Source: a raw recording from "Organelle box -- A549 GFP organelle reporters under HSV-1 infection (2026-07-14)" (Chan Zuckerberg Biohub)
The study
The archive films live A549 human lung adenocarcinoma cells, each well carrying one GFP-tagged organelle marker, uninfected or infected with mCherry-tagged herpes simplex virus 1 (HSV-1) at MOI 3, on a spinning-disk confocal.

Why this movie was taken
It is one field of many in a collection pairing organelle reporters with infection; nobody chose it for what it shows. This one is an infected field, well D4; uninfected fields of the same marker (wells A4, B4) share its layout and fixed contrast. Top left: GFP-tagged MAP1LC3B, a marker for autophagosomes, as a maximum projection that may not span the whole cell depth. Top right: label-free phase, one plane. Bottom left: the virus's mCherry, which fills infected cells, one plane. Bottom right: Hoechst (DNA), one plane. Six frames at 0, 3, 6, 9, 12 and 15 h after virus was added; 0.351 µm per pixel. Fluorescence is shown with gamma 0.7 and the brightest parts can saturate. There is no correction for bleaching, drift or focus, and cells can move, divide or detach unseen between frames.

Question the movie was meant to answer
Do the MAP1LC3B signal, cell shape, nuclei and viral mCherry change over 15 h after virus is added, and if so when and in which cells?

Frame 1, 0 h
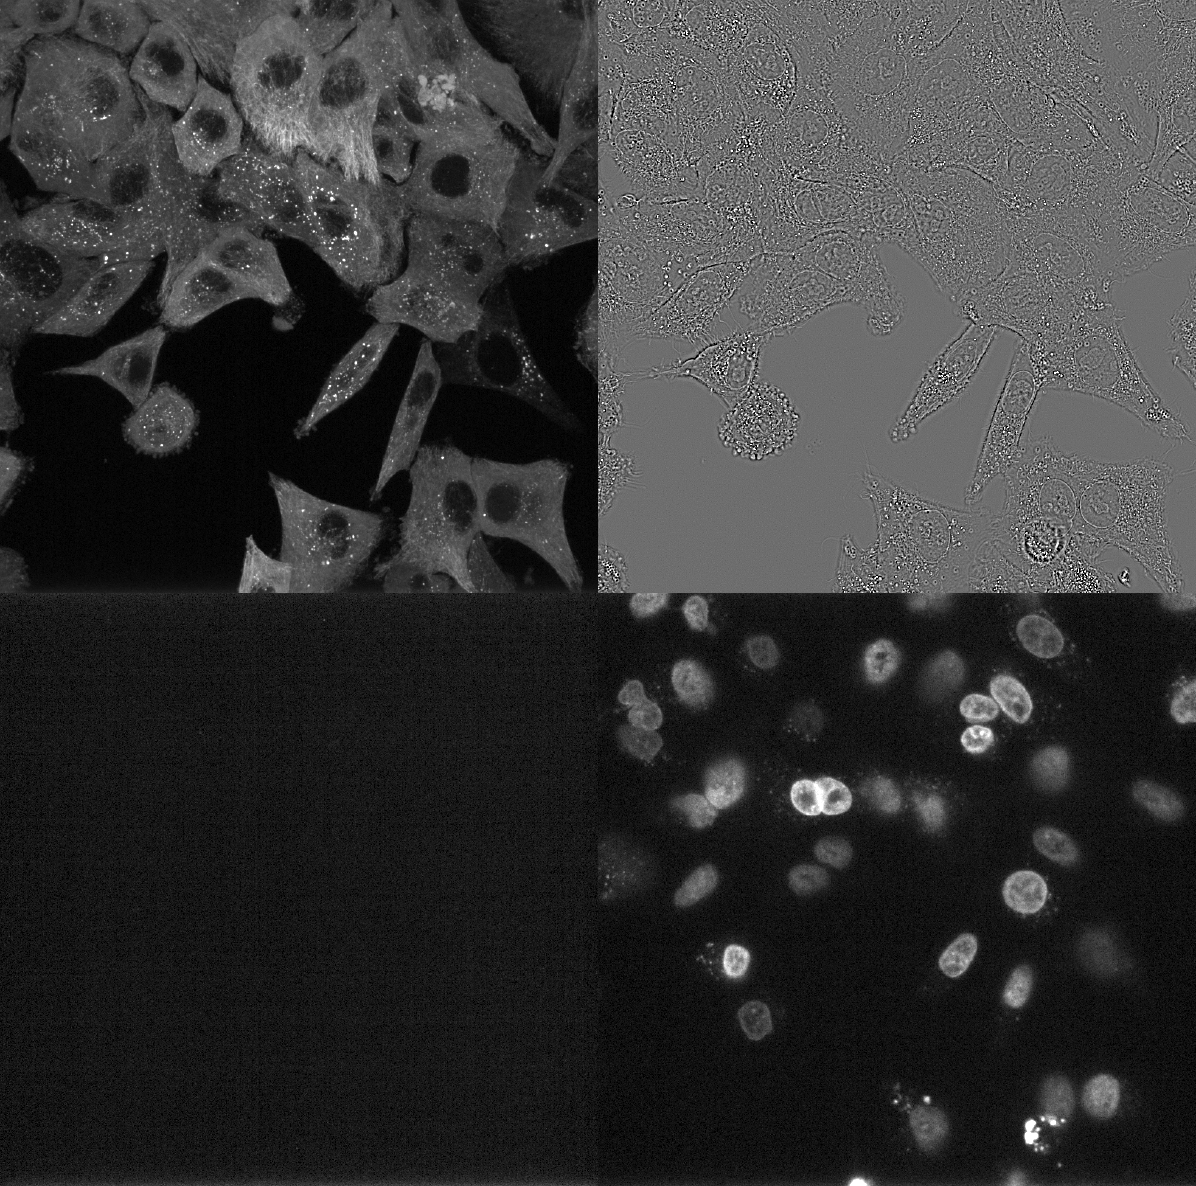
These A549 lung epithelial cells carry out autophagy, enclosing cytoplasm in membranes that later fuse with lysosomes. Soluble LC3B is spread through the cytoplasm. Once it is coupled to lipid, it gathers on autophagosomes as puncta, so dots report autophagosome number, which rises with either faster formation or slower clearance. Some dots could also be aggregates of the tagged protein.

HSV-1 delivers its DNA to the nucleus, where it transcribes and replicates its genome. In other work, viral ICP34.5 binds Beclin 1 and Us11 blocks PKR, both restraining autophagy. The experiment asks whether infection changes LC3B, and whether that accompanies mCherry expression, nuclear remodelling and rounding.

At 0 h no cell has detectable mCherry, as expected before viral genes have been expressed; this cannot show which cells have taken up virus. Basal autophagy already differs between neighbours: some cells hold dozens of puncta, often near the nucleus, while others are almost purely diffuse, with LC3B low in the nucleus. A few show fibrous LC3B, perhaps along the cytoskeleton. Most cells are flat and spread, with smooth oval nuclei. One cell is already rounded, and compact bright Hoechst fragments beside a granular round body probably mark a dying cell, too early to blame on infection.

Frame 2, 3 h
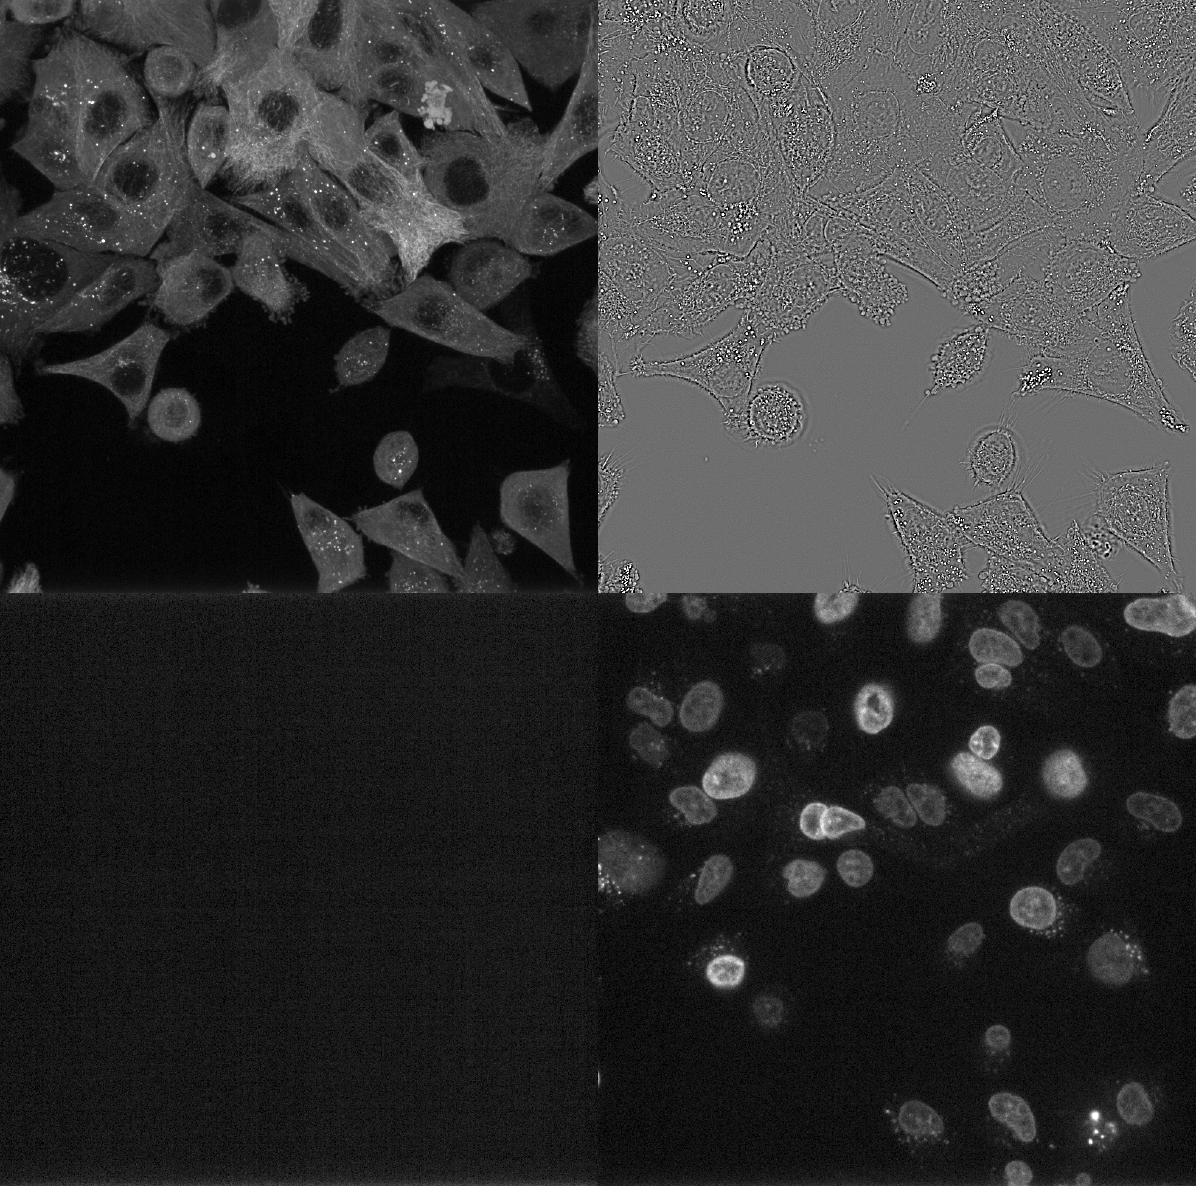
If infection is under way, it is still in a phase this reporter cannot see: no cell has detectable mCherry at 3 h. In other work, the HSV-1 immediate-early protein ICP4 already forms nuclear foci by 2 h (PMC6832731), but a fluorescent protein must still be made, mature and accumulate. Nuclei remain mostly smooth ovals with no clear marginated chromatin; many look sharper, probably because they now lie nearer the focal plane.

The cells are visibly remodelling their adhesions and migrating. Two spindle-shaped cells in the gap have shortened into compact bodies, one trailing thin retraction fibres where it probably remains anchored, and another cell within the sheet has rounded. Single uninfected cells can round too, but the area covered by cells has shrunk slightly, whereas in uninfected fields it grows over the same 3 h. Retraction has therefore probably begun before any reporter is visible, as an early effect of virus or of the inoculum itself.

Autophagy stays uneven: one large cell at the sheet's left side has a dense perinuclear cluster of LC3B puncta, while some neighbours remain diffuse. Bright puncta have thinned by about a quarter across the field, but uninfected fields lose a similar or larger share, so this does not show the virus inducing or blocking autophagy.

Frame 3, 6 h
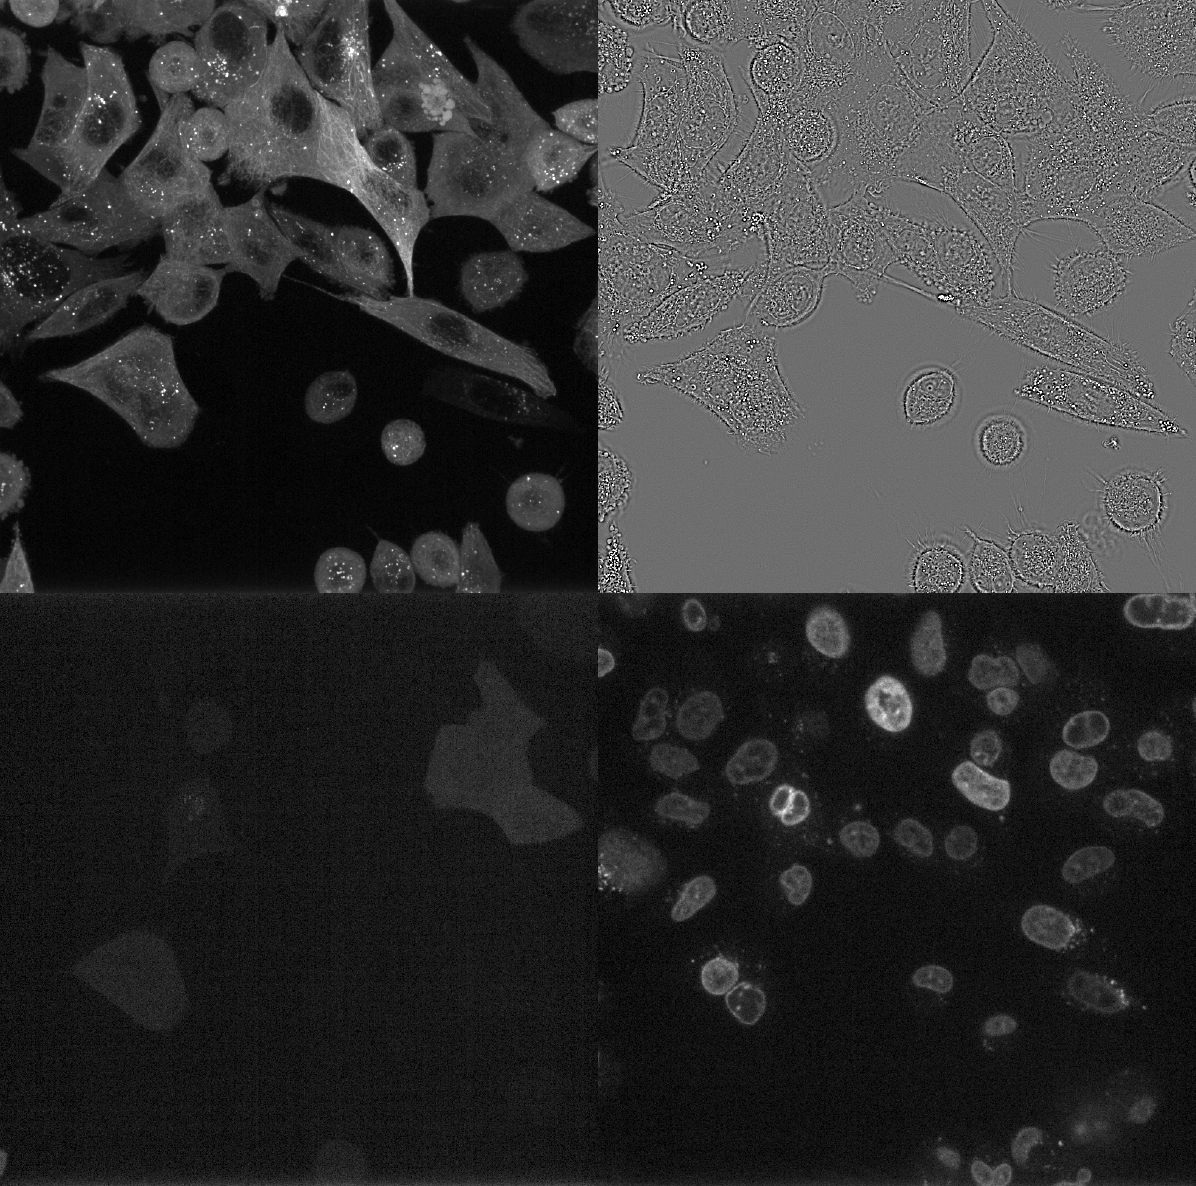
Viral gene expression has now reached detectable levels in a minority of cells, about a fifth of the cell area: mCherry first appears between 3 and 6 h, clearest in a patch within the sheet's right side and a spread cell below its left edge. That spread cell now holds two adjacent nuclei where a triangular cell and a rounded neighbour lay at 3 h, and the patch also spans several nuclei with nearly uniform mCherry. Both suggest cell fusion by viral glycoproteins, though tightly abutting cells infected together remain possible. A dimmer cell in the left cluster already carries fine mCherry speckles around its paired nuclei.

Several mCherry-positive cells have hollow-looking nuclei with Hoechst at the rim, probably chromatin pushed outward by viral replication compartments.

LC3B responds differently in the two clearest areas. The spread cell has gained bright puncta, through autophagosome formation, blocked clearance or mixing of two cells' contents, while the patch has about as many as before. In both, nuclei stand out less darkly, perhaps because thickening cells put more cytoplasm over them.

Many other cells have rounded, leaving retraction fibres and gaps, mostly without clear mCherry, so rounding does not track the reporter. Uninfected fields instead grow more confluent, so the retraction is probably a response to infection that precedes visible mCherry.

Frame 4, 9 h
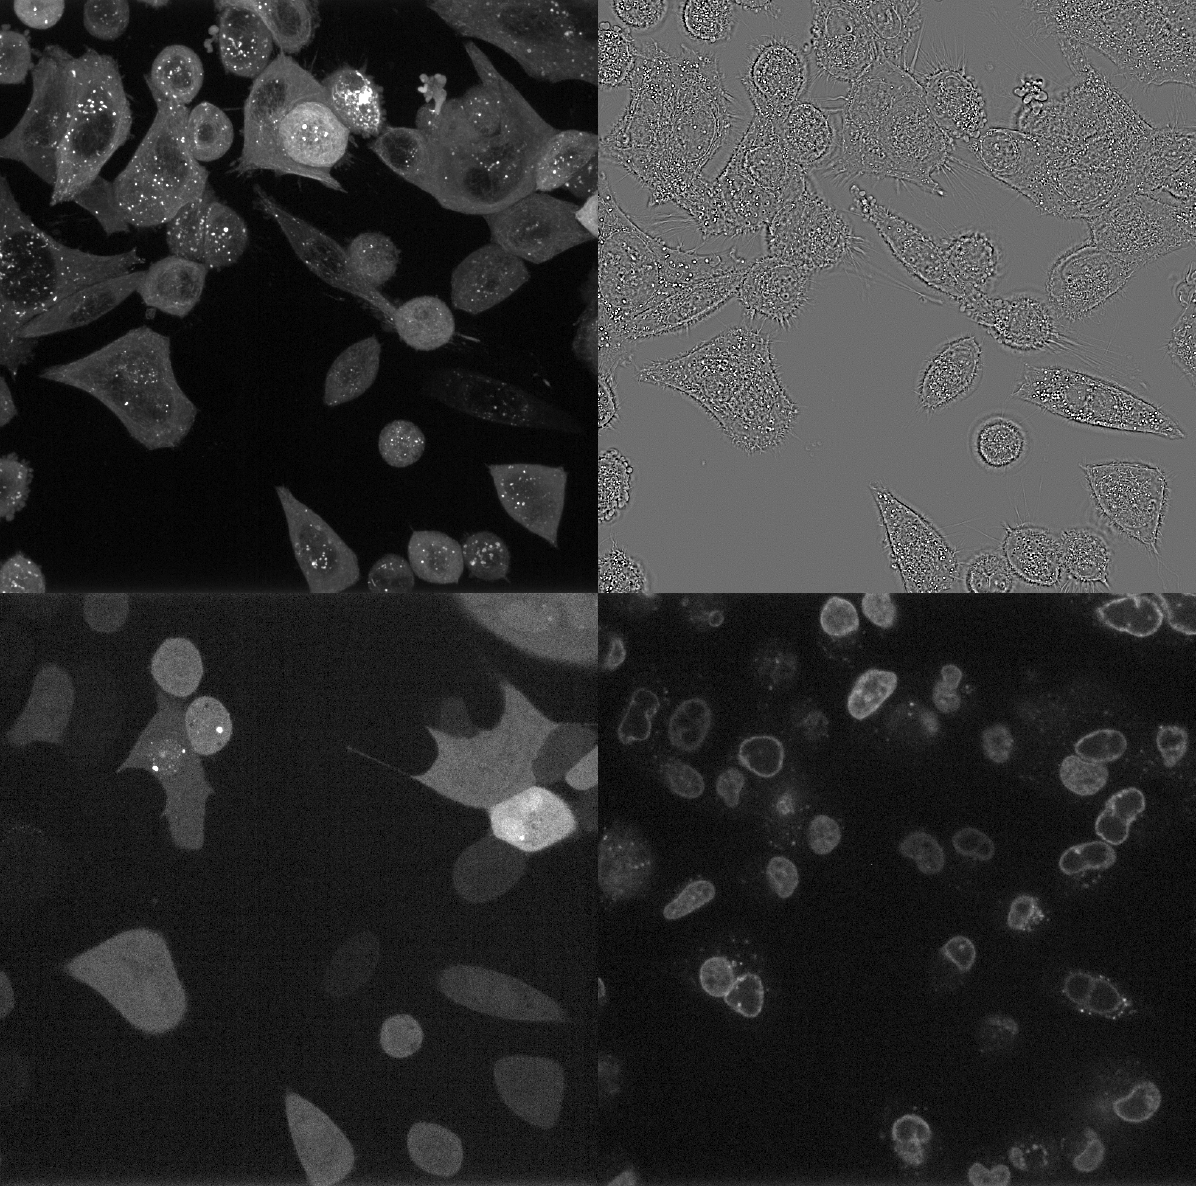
Viral gene expression has spread through much of the field and strengthened, from about a fifth of the cell area to more than half: cells without detectable mCherry at 6 h, including the small spindle cell in the gap, are now positive. Levels differ widely, so infected neighbours are probably out of step; in other work the onset of HSV-1 expression varies by more than 3 h between cells (PMC5671993). More nuclei have Hoechst confined to a rim, consistent with expanding replication compartments displacing chromatin.

The sheet is breaking into clusters. Of the two adjoining cells with fibrous LC3B, the brighter one, which carried the long extension, is no longer spread; a round cell of similar LC3B brightness now sits on its flatter neighbour and is probably that cell after retracting. A spindle cell below has apparently contracted, leaving retraction fibres. Neither site has clear mCherry. Yet some isolated round cells appear to have respread while becoming positive, so earlier rounding was partly reversible, not simply death.

One lobe of the 6 h patch is now a much brighter, sharply bounded cell, so that lobe was probably never fused; the remaining multinucleate body could still be.

LC3B puncta do not track mCherry: the brightest cell and the patch remain largely diffuse, while some mCherry-low cells hold dense puncta. This argues against a uniform autophagic response.

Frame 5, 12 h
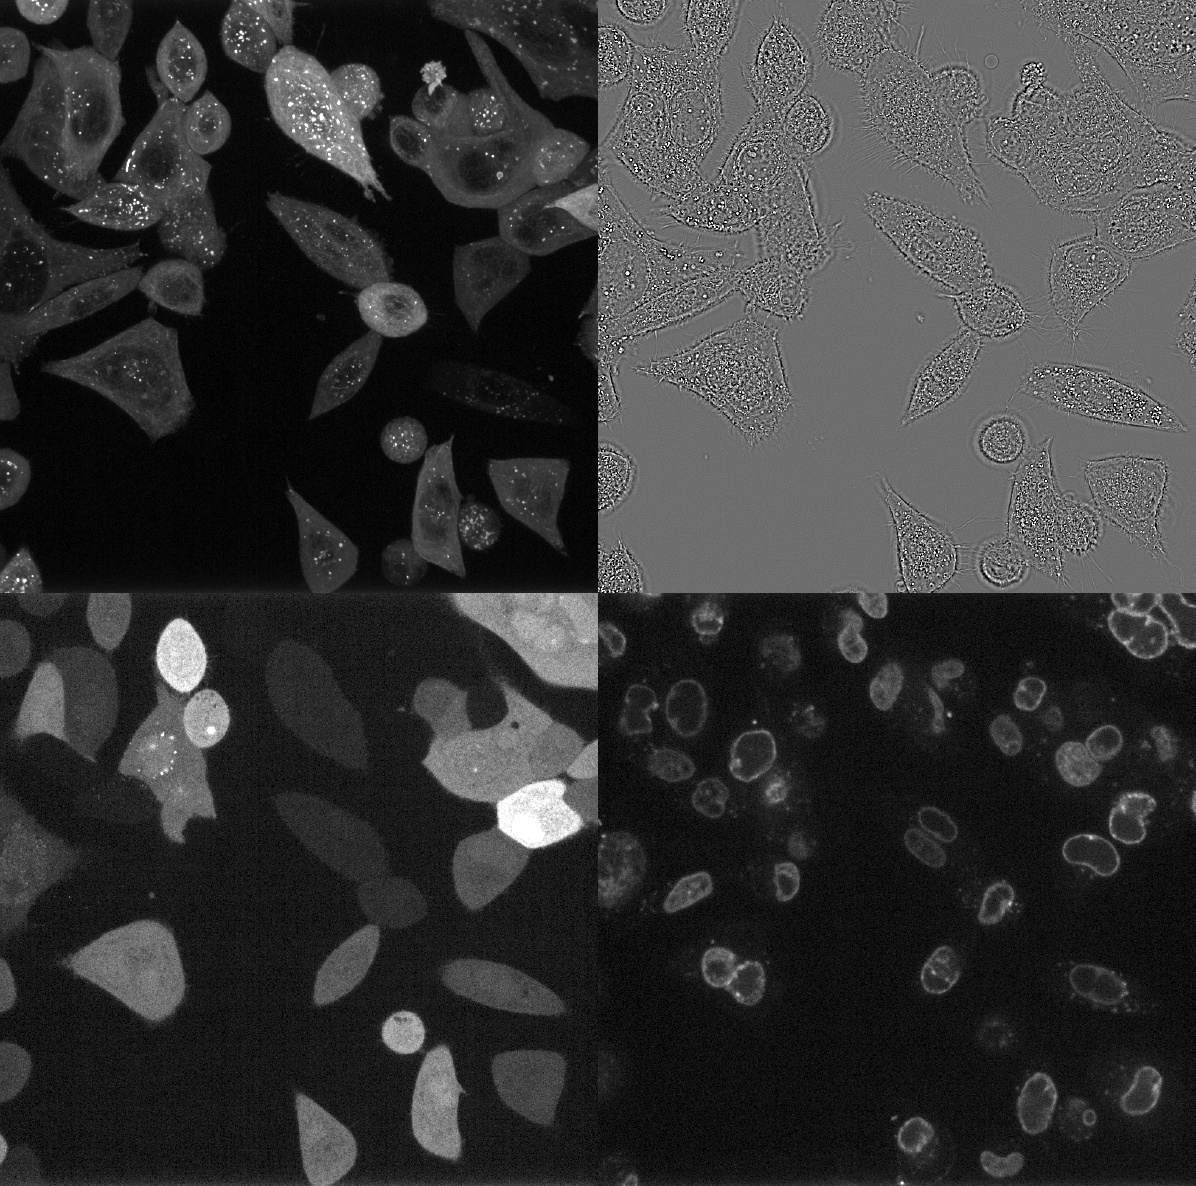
Viral gene expression is still rising and recruiting late starters, so cells remain out of step: a respread cell at the top of the left cluster now nears saturation, the large cell at the sheet's left side has gone from barely detectable to clearly positive, and the central elongated cells have only just become faintly positive. Marginated chromatin remains widespread, consistent with replication compartments filling many nuclei.

Two upper-central cells have probably merged. The LC3B-bright round cell and the flat cell beneath it now form one outline with bright diffuse LC3B throughout, uniform faint mCherry and more than one nuclear profile. Their summed LC3B at 9 h matches the total now, as expected if contents mixed and not if either cell made more. Fusion is the likeliest reading, but neither had detectable mCherry at 9 h, so viral glycoproteins are an uncertain cause and close overlap is not excluded. An elongated cell beside the gap and its rounded neighbour also appear as one outline with uniform mCherry and two adjacent nuclei. Sharp mCherry steps within the right-hand patch show that at least some touching cells have not mixed contents.

Several rounded cells have flattened or elongated. LC3B shows no single response: the large left cell has lost about two thirds of its bright puncta, perhaps through clearance or reduced formation, while an mCherry-negative round cell retains dense puncta.

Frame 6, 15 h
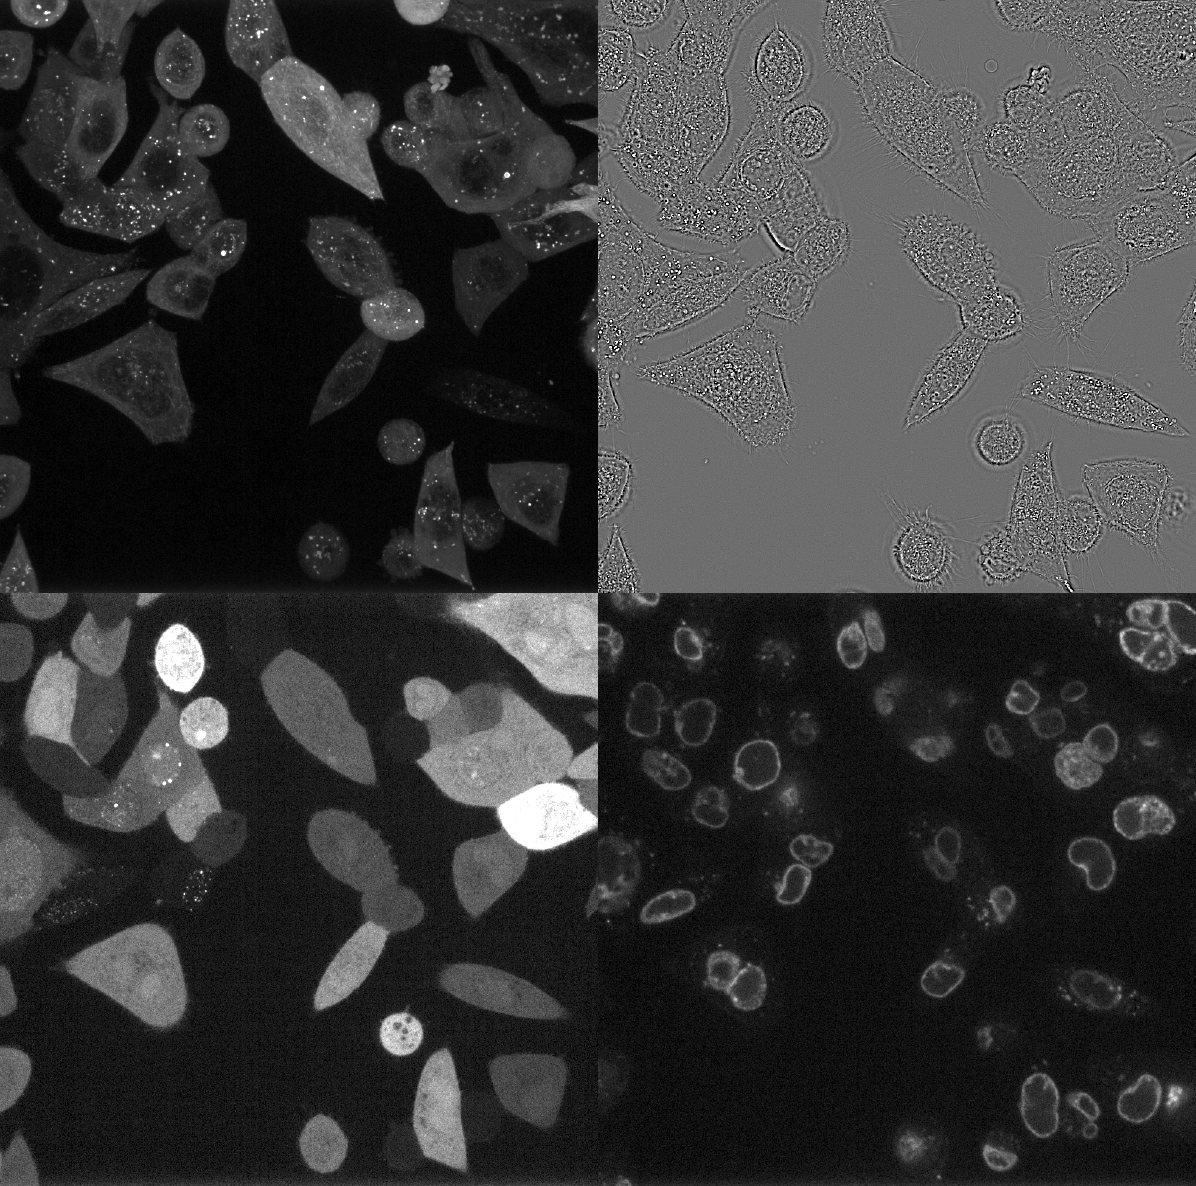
Infected cells have probably begun fusing in the left cluster. At 12 h a punctum-rich, mCherry-dark cell abutted a positive one; now mCherry and LC3B run continuously across both, with two nuclei beneath. The original positive cell held almost level while its sharply bounded lower neighbour, equally bright at 12 h, gained nearly half again, as expected if viral glycoproteins opened a passage and new mCherry was diluted. Migration of one cell over the other remains possible.

Elsewhere viral expression still climbs. The upper-central cell, probably the product of a merger, has about tripled in mCherry and lost half or more of its bright LC3B puncta, while its diffuse LC3B fell only about as much as the field's. Autophagosome formation has probably slowed or clearance caught up, perhaps through viral inhibitors, though flux was not measured and a merged cell may simply be settling. The dense puncta in the round cell near the bottom have also thinned, with almost no mCherry.

Two otherwise dim cells show mCherry speckles, in one overlying the nucleus; these could be protein foci or overlying vesicles.

Injury is uneven: the lower spindle has rounded, leaving retraction fibres, and a round cell's mCherry-excluding vacuoles have become prominent. Most positive cells stay attached and retain mCherry, arguing against widespread lysis by 15 h.

